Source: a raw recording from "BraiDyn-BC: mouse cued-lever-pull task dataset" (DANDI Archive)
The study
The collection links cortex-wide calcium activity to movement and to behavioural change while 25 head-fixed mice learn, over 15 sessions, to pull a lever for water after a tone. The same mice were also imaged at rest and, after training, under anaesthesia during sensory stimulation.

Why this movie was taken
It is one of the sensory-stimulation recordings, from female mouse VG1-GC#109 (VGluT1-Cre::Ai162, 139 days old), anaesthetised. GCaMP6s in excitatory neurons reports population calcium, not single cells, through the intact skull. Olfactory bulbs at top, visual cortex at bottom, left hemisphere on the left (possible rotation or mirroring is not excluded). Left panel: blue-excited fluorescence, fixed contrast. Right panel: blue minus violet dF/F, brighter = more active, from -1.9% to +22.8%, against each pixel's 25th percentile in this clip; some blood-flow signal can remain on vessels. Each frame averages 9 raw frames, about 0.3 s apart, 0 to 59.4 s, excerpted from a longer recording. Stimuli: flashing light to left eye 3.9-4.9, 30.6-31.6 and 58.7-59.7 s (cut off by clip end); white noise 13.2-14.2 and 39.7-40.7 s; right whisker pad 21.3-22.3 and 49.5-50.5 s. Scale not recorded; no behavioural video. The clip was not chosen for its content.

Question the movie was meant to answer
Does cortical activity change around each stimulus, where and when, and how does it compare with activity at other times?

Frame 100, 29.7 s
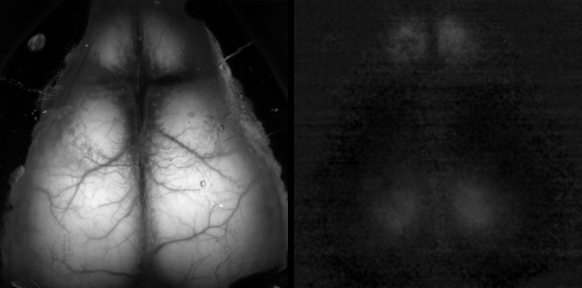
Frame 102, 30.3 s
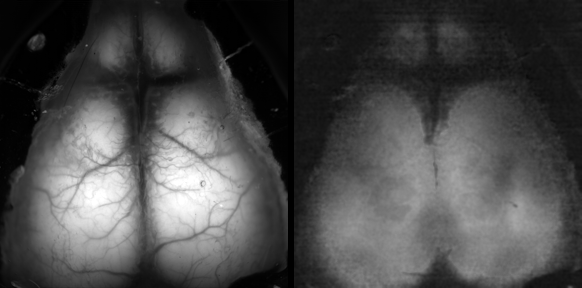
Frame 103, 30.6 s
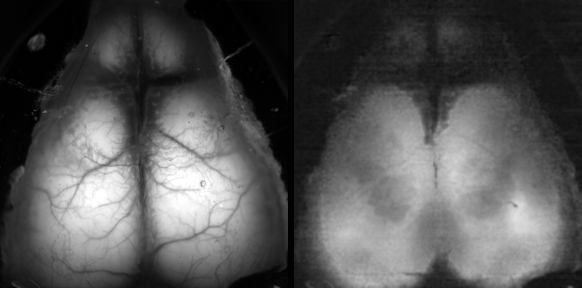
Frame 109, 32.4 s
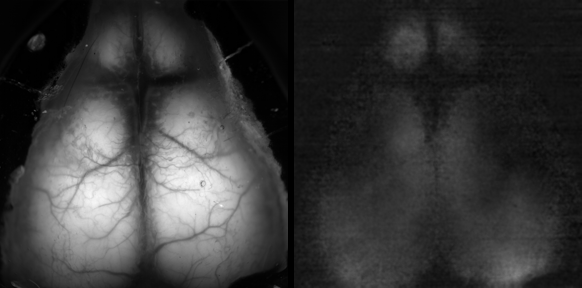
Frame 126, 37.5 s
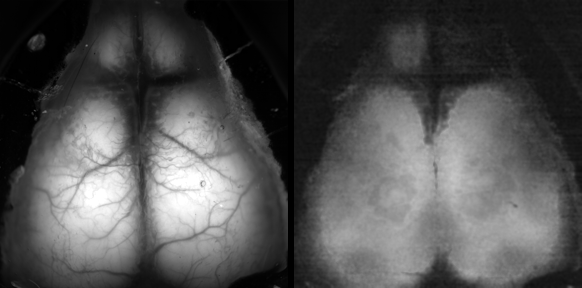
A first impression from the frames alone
The patches that ignite some up states are nearly the same places that end up weakest in them. The paired foci that are active almost alone at 29.7 s overlap the paired patches that are dimmest by 30.6 s. At 36.6-37.5 s the left patch leads, appears as a bright centre in a dimmer ring, then is among the weakest sites by 39.0 s. A faint spot returns in the left patch alone at 42.3 s while the surroundings are quiet. Excitable cells there may fire first and then be shut down early by strong local inhibition, synaptic depression or potassium currents; the ring could be surround inhibition or a small body-map subdivision. These mechanisms are guesses. Early firing followed by quick local shutdown would separate where an event starts from where it is strong, which the notes touch on without identifying the overlap.

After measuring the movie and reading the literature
Wave start spots partly overlap usual weak spots
In one anaesthetised mouse, paired spots where brain-activity waves sometimes start partly overlap patches that end up dimmer than their neighbours, but those patches were dimmer in most waves (20 of 24 on the left, 21 of 24 on the right), mostly ones they did not lead, so no link between starting a wave and ending weak could be shown.

Tests that are missing or against me come first. Atlas registration, the violet channel itself, 30 Hz timing and cell-type recordings could not be had. A reverse overlap test went partly for the first reader, and the test of cause has only four or five informative events.

The parts seen by the first reader are real. Two posterior spots are active nearly alone at 29.7 s, the left leads at 36.6 s, and a small left spot returns at 42.3 s. Paired darker patches follow. All but the faint ring persist in blue light alone.

Are they the same places? Partly. The core of the 29.7 s foci overlaps the later dips no more than a randomly shifted spot (0.13/0.18 against 0.15) and ends at average brightness. But the posterior-medial dip itself was among the earlier tissue, at the 81-90th percentile: inside the broad early zone, off its core. The 36.6 s focus matches the 39.0 s dips well (0.88/0.66, p 0.03-0.05), but by then a second wave is rising, and near the first peak overlap is at chance.

Does starting a wave make the patch weak? That is not shown. Across 24 events in this one mouse on two days, the patch is a relative dip in 20 (left) and 21 (right), including 16 of 20 and 16 of 19 that it did not clearly lead. At 14.4 s the start pixels were early and strong. At 22.2 s the dip is as deep with no lead (0.00 s left, -0.05 s right). Still, all four and five led events had a dip, late contrast leaned deeper after leading (p 0.27 and 0.21), and on day 138 start pixels ended in the bottom quartile 0.6 s after the peak in 7 of 12 focal events. With so few led events, local shutdown stays open.

I favour a recurring regional amplitude map with start sites that move. Peak maps repeat between events (r 0.41-0.70 in four movies) and start maps hardly do (0.02-0.17), although early maps are noisier. Start pixels overlapped the dips above chance in only 8 of 55 events.

Could processing do this? Each pixel is scaled to its own 25th percentile in the clip, so baseline fluorescence and expression can shape a fixed dip; subtracting each event's trough keeps it. Nine-frame averaging makes leads of 0.05-0.11 s interpolated, below the 0.3 s frame. A 60 s excerpt per day limits counts. Repeated frames and saturation do not explain it.

The nearest paper I opened, PMC7189682, maps origins and local excitability separately; the source does not treat this in the passages read.

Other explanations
1) Early firing then local inhibition, depression or K+ currents (first reader). Predicts deeper or shorter activity when leading. For: led events all dip (4/4, 5/5), late contrast leans that way, right width median -0.3 s (p 0.85); the 30.6 s late contrast (-18/-21%) is among the deepest; on day 138, seed pixels of 7/12 focal events are in the bottom quartile 0.6 s after peak (4/12 at peak). Against: dips in events not led; rho of early activity with peak contrast is positive (L +0.43, p 0.03; R +0.24, p 0.27); left width unchanged (p 0.88); F100 half-height widths longer than mean at 29.7 and 36.6 s (1.8 vs 1.57, 1.2 vs 1.12 s); the focal-start bottom-quartile count in this movie is 2/7 at peak and 2/7 later. 0.2.
2) Refractoriness in the 36.6/39.0 s doublet only. For: overlap at f131. Against: as deep a dip at 22.2 s after a quiet period (-27/-26 vs -21/-24%); other close pairs are few (14.4 s L +10, R +2; day 138 56.7 s L -6, R -19). 0.1.
3) Blood flow or correction: foci and dips persist in blue alone; the ring does not clearly. 0.05.
4) Expression, baseline or optics as the cause of the fixed dip: not separable; compatible with the best explanation, so not part of the sum.

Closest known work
Nearest: PMC7189682 (opened, passages): GCaMP6f slow waves under ketamine; plots wave origin points and a per-pixel excitability map separately. Same: origin and a local response property mapped apart. Differs: excitability from rise curvature, not peak amplitude; left hemisphere only; other anaesthetic. Left as new: only the description of this paired patch and its origin-against-dip comparison in one mouse.
PMC5401891 (opened, passages): slow-wave motifs, two starting in somatosensory cortex; no weak-at-peak patch in the passages read.
PMC7835516 (opened, passages): rat burst suppression from a shifting focus, largely mirrored between hemispheres; no peak map in the passages read.
PMC10011502 (opened, passages): propagation modes and model.
PMC10831958 (not opened). Kuroki 2018 (cited by source, not found, not read): a lead only.

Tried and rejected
Two mask definitions and a shift null, reverse test, onset ranks in 10 events, automatic starts in 4 anaesthetised movies, registered lead tests in 24 events, blue-only control. My first draft said 'beside, not within' and gave low odds to shutdown; the reverse test and the small number of led events made me withdraw both. Two scripts failed on code errors and were redone. Multiple tests uncorrected.
Not possible: atlas registration, the violet channel directly, 30 Hz timing, layer or cell-type recording.

